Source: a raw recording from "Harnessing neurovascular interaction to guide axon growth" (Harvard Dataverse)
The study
The authors grow human brain endothelial cells (hCMEC/D3, unlabelled) and GFP-labelled human brain pericytes together in collagen/hyaluronan gels inside microfluidic devices, with or without interstitial flow, and test the vessels they form. No neurons or axons are described in this assay.

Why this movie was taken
It is one of many barrier-assay recordings, made at several stage positions per device, with or without thrombin (10 U/mL) to disrupt the barrier. This one is a high-hyaluronan gel, read from the file name as static culture (no flow during growth); no thrombin is named. Day 5 per the paper. 4-kDa FITC-dextran is perfused through the gel, outside the vessels. Grey is 488 nm fluorescence: GFP (bright cells) and dextran (diffuse) share this channel; cells or spaces that exclude dye look dark. Single confocal plane, 39 frames, 92.6 s apart, 0 to 58.7 min, 0.82 µm/pixel. Time 0 is the first frame; perfusion onset and pump rate are unrecorded. Smoothed and shrunk, fixed contrast, gamma 0.7, not registered: gel or focus drift can move cells or take them out of the plane. The field need not contain a lumen.

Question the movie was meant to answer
How does dextran fluorescence change over time in the gel and inside any vessel lumens in the plane?

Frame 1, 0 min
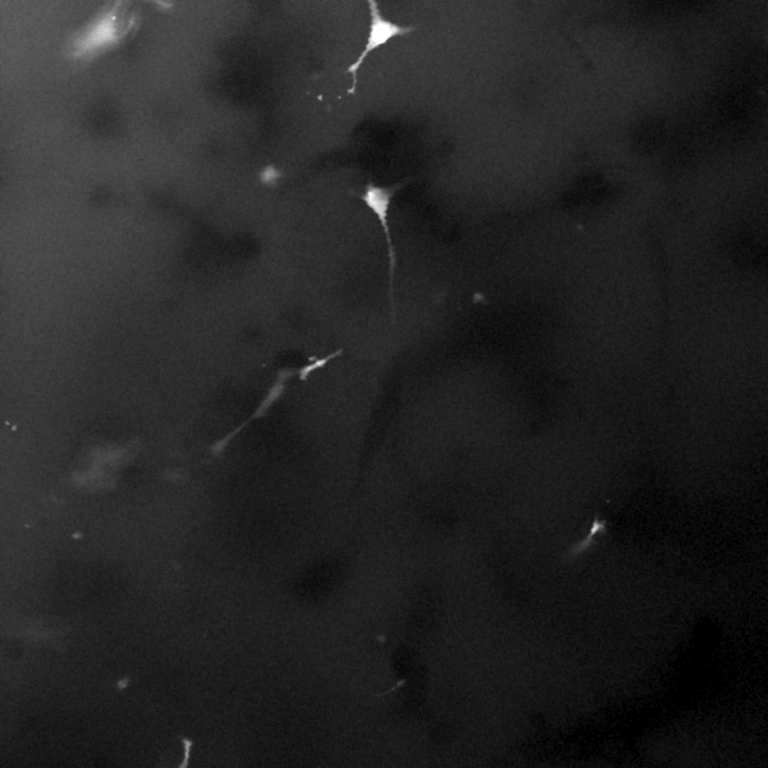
The gel holds two interacting cell types. Unlabelled brain endothelial cells can assemble into cords or tubes and seal their contacts with junctions. GFP pericytes, in the body, wrap such vessels, sharing basement membrane and helping to tighten the barrier. The 4-kDa dextran is small enough to move readily through hydrated collagen/hyaluronan by diffusion and any pumped flow, but intact membranes exclude it and endothelial junctions should slow it. The test is therefore whether dextran filling the matrix also enters spaces enclosed by endothelium.

At this first time point the gel probably already contains some dextran, with more along one side and less toward the opposite corner; this fits supply from one side, though uneven illumination could contribute. Pericytes are spread, with compact bodies and long, thin processes reaching through the matrix, one running about 100 µm from its cell body. Several lie against dark, rounded or branching regions that exclude dye. These are probably endothelial cells or cords, many blurred because they lie partly outside the plane, and the contact suggests, but does not prove, pericyte association. None shows a clear wall around a lumen, so a dark region could be cell bodies as easily as a sealed space. Small bright specks near some pericytes may be process fragments or debris.

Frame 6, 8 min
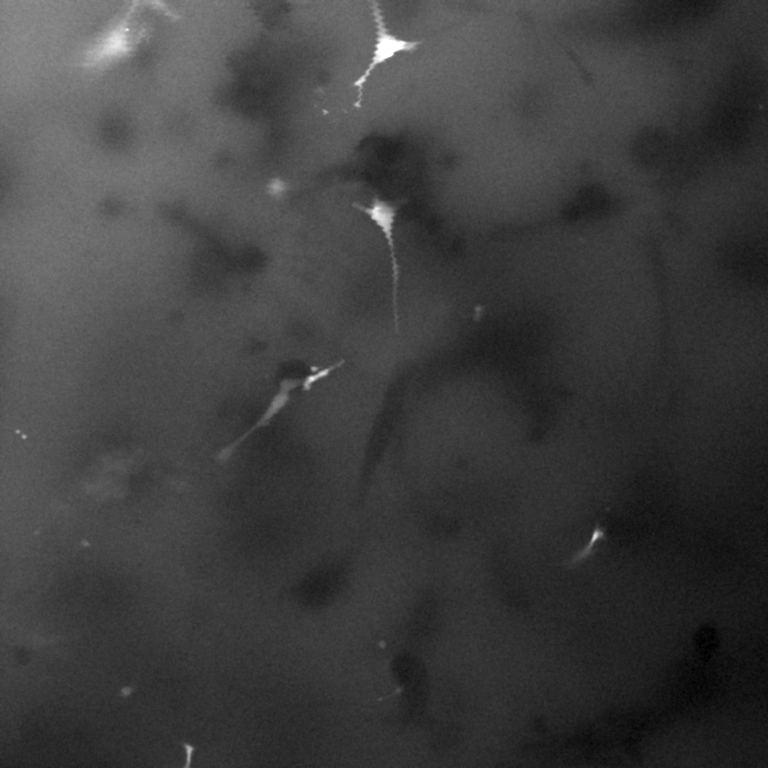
Dextran is loading fast into the matrix. Interstitial fluorescence roughly doubles over these eight minutes, rising everywhere but gaining most on the upper-left side and lagging toward the lower-right corner. This strengthens the reading of supply from one side, since uneven illumination alone would not brighten over time. In water a 4-kDa FITC-dextran diffuses at about 150 µm²/s [PMC3821608], so it could cross this field in roughly 20 minutes by diffusion, longer if the gel slows it, and a contribution from pumped flow cannot be separated out here.

The probable endothelial cells and cords now stand out better because dye surrounds them while they still largely exclude it; a rounded cell near the least-filled corner has become distinct this way. Any slight brightening over them may be out-of-focus matrix light. No lumen is resolved, so this shows exclusion by cells, not a tested junctional barrier.

Pericytes keep their overall form and move together with neighbouring dark cells, by about 13 µm near the top but only about 5 µm among the lowest cells. That suggests gel drift or deformation, perhaps from perfusion, rather than migration. A short side process of the central pericyte brightens while one on its other flank fades, which a small tilt or focus shift explains better than remodelling. Their serrated edges are probably a scanning artefact.

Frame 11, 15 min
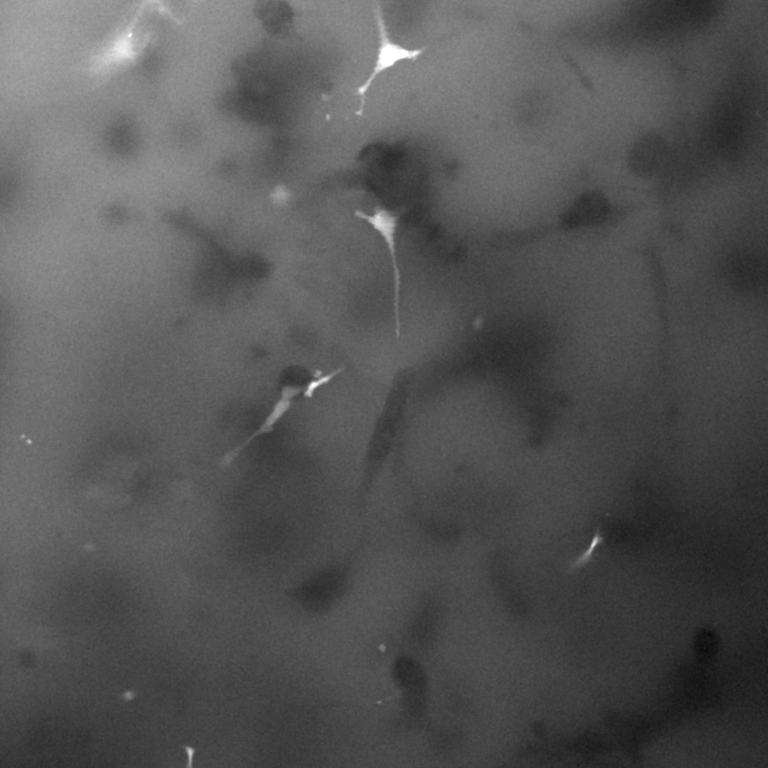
Dextran keeps loading the matrix at about the same pace, and the probable endothelial cells still exclude it. Interstitial fluorescence climbs without a sharp front and now reaches well into the far side, but the lower-right corner still lags, so the gel has not equilibrated. Diffusion through the open, hydrated network, with or without pumped flow, would explain this.

As the surrounding dye brightens, an elongated, spindle-shaped cell near the centre and several rounded cells gain clearer outlines, although a small focus shift may contribute. The spindle's mottled interior could be cytoplasm and organelles; without a continuous wall around a bright or dark cavity, it cannot be called a lumen. Intact cell membranes are enough to explain the exclusion, so junctional tightness remains untested.

Pericytes keep their dark neighbours. Cells near the top shift about 7–8 µm and the lowest cells only about 1–3 µm, again suggesting gel deformation. The central pericyte's short side process and the left-hand pericyte's body both brighten further; two cells changing together points to their moving into the optical section rather than to growth.

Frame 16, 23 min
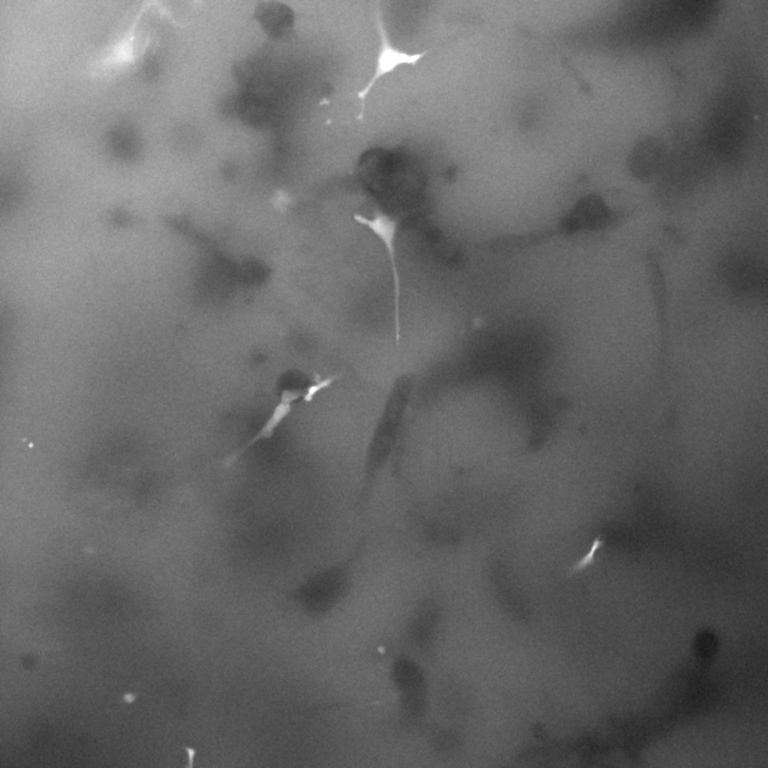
Dextran is still spreading through the matrix, while the probable endothelial cells remain dark against it, so their membranes still appear to exclude most of the tracer. The matrix gains about as much signal as in the preceding interval, everywhere and without a front, and the far lower-right corner, though much brighter than before, still lags. Loading is therefore incomplete, and diffusion with or without flow remains enough to explain it.

The better contrast shows more of how the cells are arranged. A rounded dark cell on the right has a thin process pointing toward the dark cluster beside the central pericyte, and a slender cell stands out further right. Such contacts could be part of cord assembly, but these processes were faintly visible before and did not visibly grow. The cluster now looks like several rounded bodies, one with a dark rim and paler interior; overlapping cells or out-of-focus matrix light could produce this, so it is not evidence of a lumen or leak. Small pale spots are now distinct inside the central spindle.

Pericytes keep their neighbours, with shared drift of about 4 µm near the top and 2 µm or less among the lowest cells. The central pericyte's short side process and the far end of its long process keep brightening as the optical section shifts.

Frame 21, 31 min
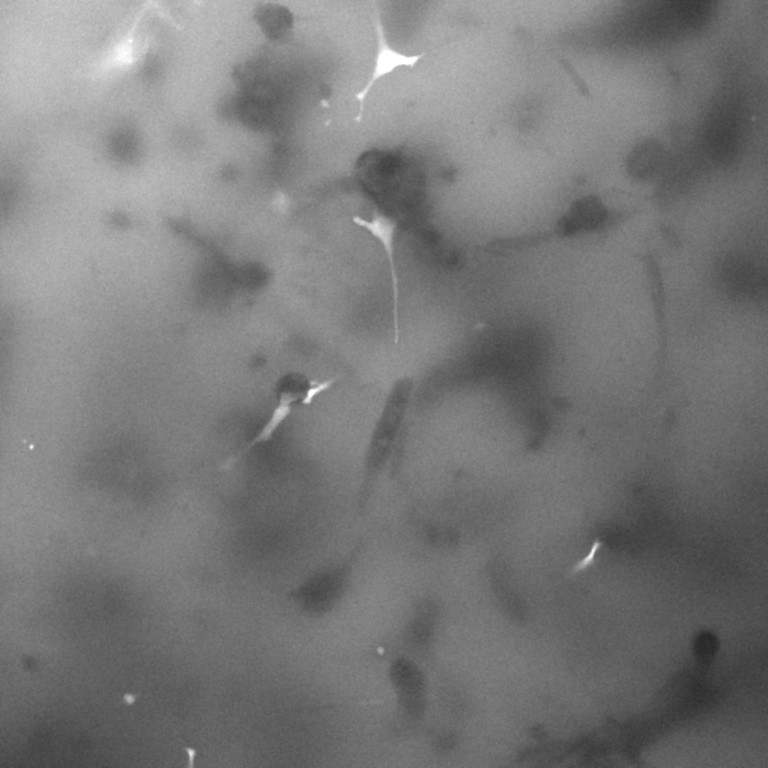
Dextran continues to load the matrix at nearly the same absolute pace, and its supply-side gradient persists. The lagging lower-right side now gains about as much signal as the supply side, so a pale patch of dye-filled matrix shows beyond the branching dark structure there. That structure, possibly an endothelial cord, still looks dark beside it, but it is blurred and shows no wall or cavity, so exclusion by cell bodies remains the simplest explanation.

The probable endothelial cells have not filled to the level of the matrix. The rounded cell at lower right is darkest at its centre, at about 40% of the matrix around it. The round cell against the left-hand pericyte and the central spindle brighten almost in proportion to the matrix, staying at a little under 60% of it. Light from dye above and below the plane would scale like this; slow fluid-phase uptake cannot be excluded but is not demonstrated.

Pericytes keep their dark neighbours, with shared drift of only about 3 µm or less. Neither cell type visibly remodels its contacts, and junctional permeability is still untested.

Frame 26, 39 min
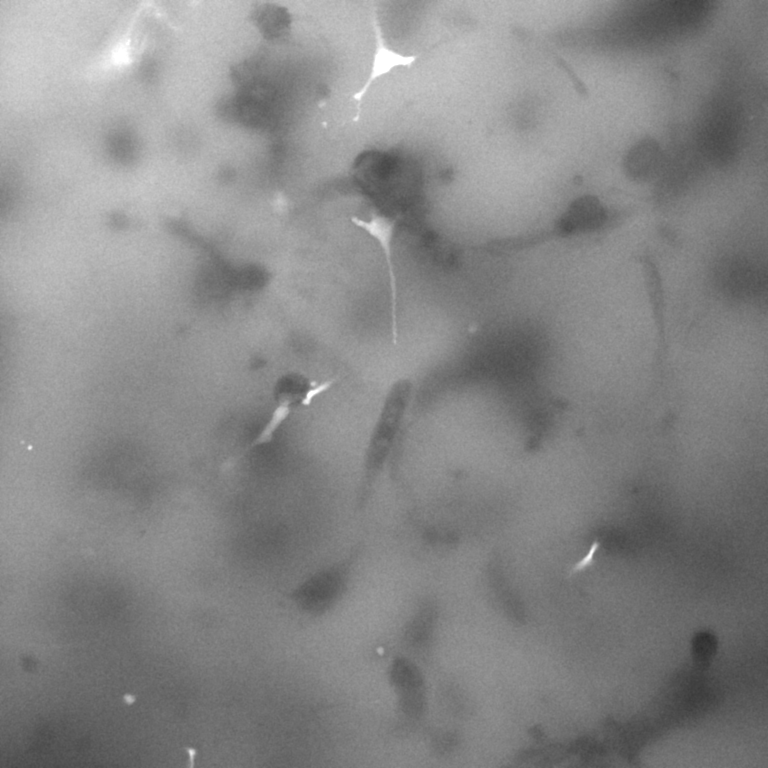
Dextran continues to enter, and the matrix is starting to even out: the far lower-right side gains slightly more signal than the supply side over this interval, although it remains dimmer. A source region approaching its final level while dye keeps spreading away from it would do this. The probable endothelial cells stay darker than the surrounding gel. The rounded lower-right cell remains especially dark, so its membrane still appears to be keeping most of the tracer out nearly 40 minutes into the recording.

The central spindle-shaped cell shows its pale internal spots more distinctly. In other endothelial cultures, intracellular vacuoles fuse to build a lumen [PMC5598984], but these spots were already present and could equally be organelles or out-of-focus light. They stay in the same places within the cell, brighten nearly in step with the matrix and do not join into a continuous cavity.

Pericytes keep their dark neighbours and long processes. The thin neck of the left-hand pericyte's far process is fading while its far tip stays visible, and the central pericyte's short side process, which had been brightening, now dims. This fits cells passing through the optical section better than retraction or growth. Shared drift is about 2 µm or less. With no lumen resolved, endothelial junctions remain untested.

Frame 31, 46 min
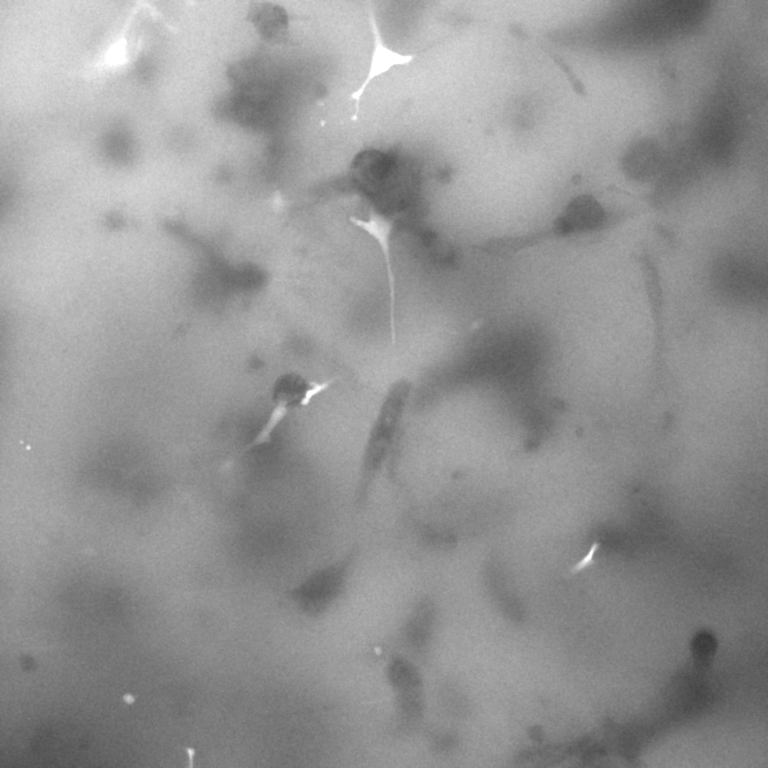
Dextran is still accumulating in the matrix at about the pace of the preceding interval. The far lower-right region again gains more than the supply side, so the supply-side gradient is flattening but remains. Dye delivery and spreading have therefore not reached a uniform steady state, and continued diffusion, with or without pumped flow, is enough to explain the rise.

The probable endothelial cells remain darker than the surrounding gel, consistent with continued exclusion by their membranes. The rounded lower-right cell brightens only along with the matrix, holding at a little over 40% of it, and the central spindle holds near 60%, with its internal spots slightly crisper. Cells that were steadily taking up tracer would be expected to gain on the matrix, so out-of-focus dye light explains these two better. Neither cell develops a continuous cavity.

Pericytes keep their contacts with dark neighbours and shift only about 2 µm or less together with them, so active migration is not evident. The central pericyte's short side process and the left-hand pericyte's body both dim, as expected if they are leaving the optical section together. Without a resolved lumen, the stable exclusion still reports on cell bodies, not on endothelial junctions.

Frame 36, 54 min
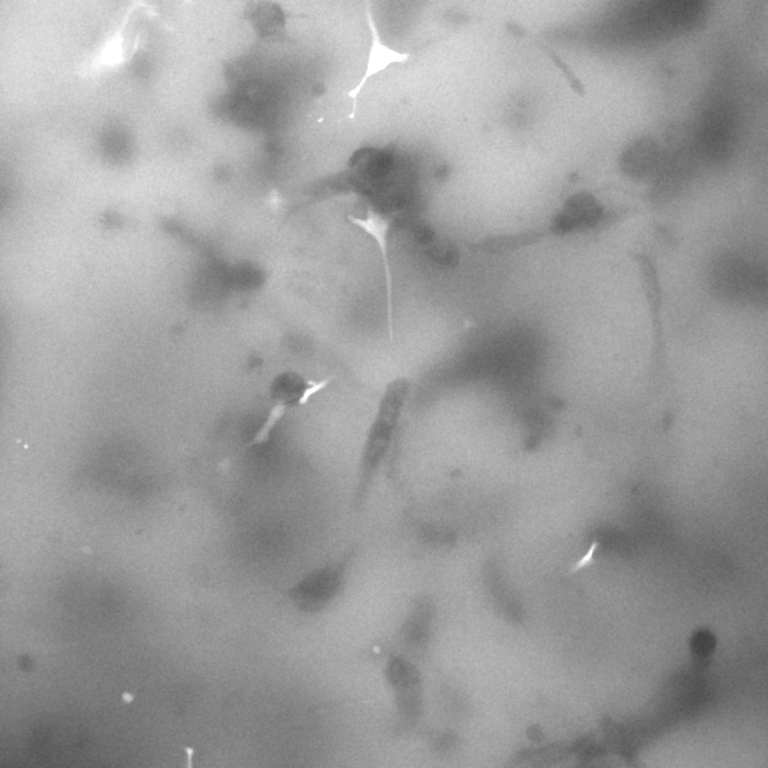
Dextran loading now slows. Over this interval the matrix gains clearly less than over the one before; the supply side has almost levelled off, while the far lower-right region is still rising and so catches up a little. The gel has still not equilibrated after nearly an hour of recording, and by now the lower-left margin is about as dim as the lower-right.

The probable endothelial cells remain dark against this brighter matrix. The rounded lower-right cell brightens slightly with its surroundings and stays below half their level, with its centre still the darkest part. The central spindle's pale spots keep their positions and nearly the same contrast, neither filling nor joining. Both behave as intact cells seen against a brighter background, though some slow uptake cannot be ruled out. The paler-centred body in the cluster beside the central pericyte keeps its crisp rim, but it does not resolve into an endothelium-lined lumen.

Pericytes keep their dark neighbours while drifting with them by about 1–3 µm, most near the top. The neck of the left-hand pericyte's far process and the central pericyte's short side process dim further, probably as they leave the plane. Junctional permeability remains untested.

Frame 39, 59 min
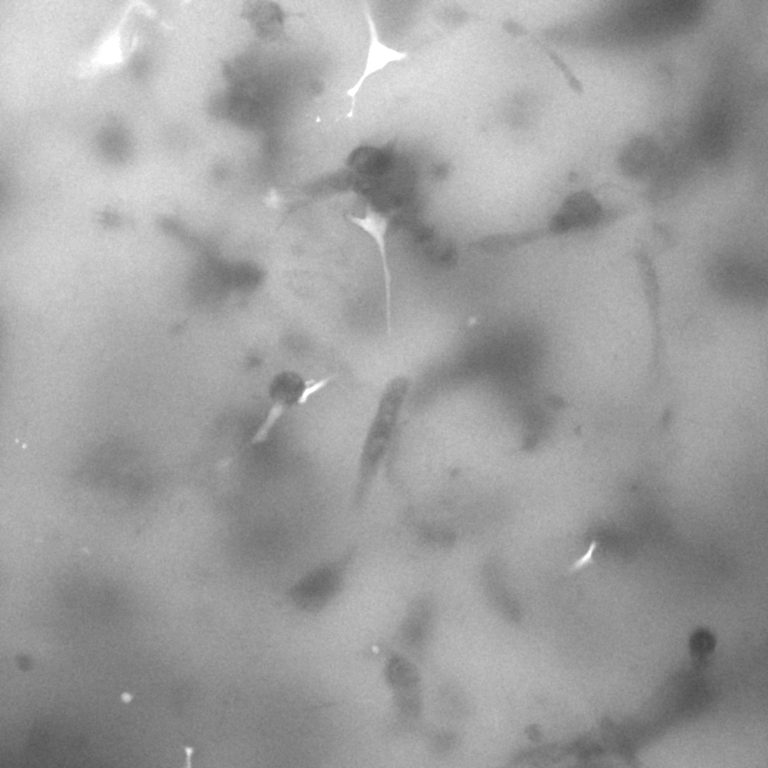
The gel ends the recording still loading and still uneven. Matrix fluorescence rises slowly but steadily over these five minutes: the supply side is close to level, while the far lower-right matrix keeps gaining several per cent and so narrows the difference. The slowing fits a gel approaching its final dye level, but the far side has not reached a plateau.

The probable endothelial cells stay darker than the dye around them. The rounded lower-right cell is still below half the level of its surroundings and has brightened only in step with them. The central spindle keeps its pale spots without filling.

Pericytes keep their dark neighbours, with only about 1 µm of drift. The far end of the central pericyte's long process and its short side process dim a little more, probably by leaving the plane, though a small retraction cannot be excluded.

Over the hour, this field shows dextran loading the matrix and lasting exclusion by probable cells or cords. With no resolved lumen, it neither demonstrates nor refutes an endothelial junctional barrier.

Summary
This co-culture places brain endothelial cells and GFP pericytes in a hydrated collagen/hyaluronan gel, through which 4-kDa dextran moves by diffusion, with or without pumped flow. At 0 min the probable supply side was already brighter. Dextran fluorescence then rose through the matrix without a sharp front, at a fairly constant pace at first, slightly slower from about 31 min, and clearly slower after about 46 min. The supply side was almost level by 54 min, while the far lower-right matrix was still gaining at 59 min. The far corner region, which also holds dark cells, went from under a tenth of the supply side to about half of it.

The dark rounded, spindle-shaped and branching bodies, probably endothelial cells and cords, stayed darker than the matrix throughout, as expected if membranes exclude most dextran. Their own signal also rose, closely tracking the matrix: from 15 min the spindle stayed near 55–60% of it. Out-of-focus dye light would behave this way. One lower dark cell gained on the matrix, from about half to two-thirds of its level, so focus change or some uptake cannot be excluded. Pericytes kept their overall form and dark neighbours. Most displacement was shared and came early, fitting gel drift or deformation rather than migration.

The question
The movie answers this partly. For the gel, the answer is clear: interstitial dextran fluorescence increased across the field from 0 to 59 min, slowed after about 46 min and was still uneven at the end. For lumens, there is no answer, because no frame shows a continuous endothelial wall around a cavity. The central spindle and rounded lower-right cell remain darker than the matrix at 15, 31, 46 and 59 min, but that tests cell exclusion, not junctions. Their rising absolute signal cannot be read as leak in one plane. The movie therefore gives no permeability value and no evidence about thrombin, flow or hyaluronan, since it contains no comparison.

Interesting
The central and left-hand pericytes stay beside dark rounded cells throughout. In other 3D co-cultures endothelial cells recruit pericytes to their tubes [PMC9441561], so this could be early recruitment before a tube forms. Confidence is moderate for proximity, low for true contact. Z-stacks with CD31 and laminin staining, compared with randomised cell positions, would test it.

The central spindle contains a row of pale spots, distinct by about 23 min and fixed in place within the cell to the end. They could be vacuoles that precede a lumen, but organelles or overlying light are equally possible; confidence is low. A membrane dye, a second-colour dextran and high-resolution z-stacks could separate these.

The upper pericyte and its surroundings shift about 20 µm by 15 min and about 24 µm by 31 min, against 7–9 µm for the lowest cells, then drift partly back by 59 min. The distance between top and bottom cells shortens by about 15 µm, so the gel deforms or tilts. The central pericyte's short side process brightens to about 31 min and then dims, which suggests motion through the plane too. Three other fields of this series show a similar out-and-back drift, so part of it is probably shared sample or stage motion; perfusion may add deformation. Confidence is high for unequal displacement, low for the cause. Embedded beads, recorded pressure and an unperfused control would test it.

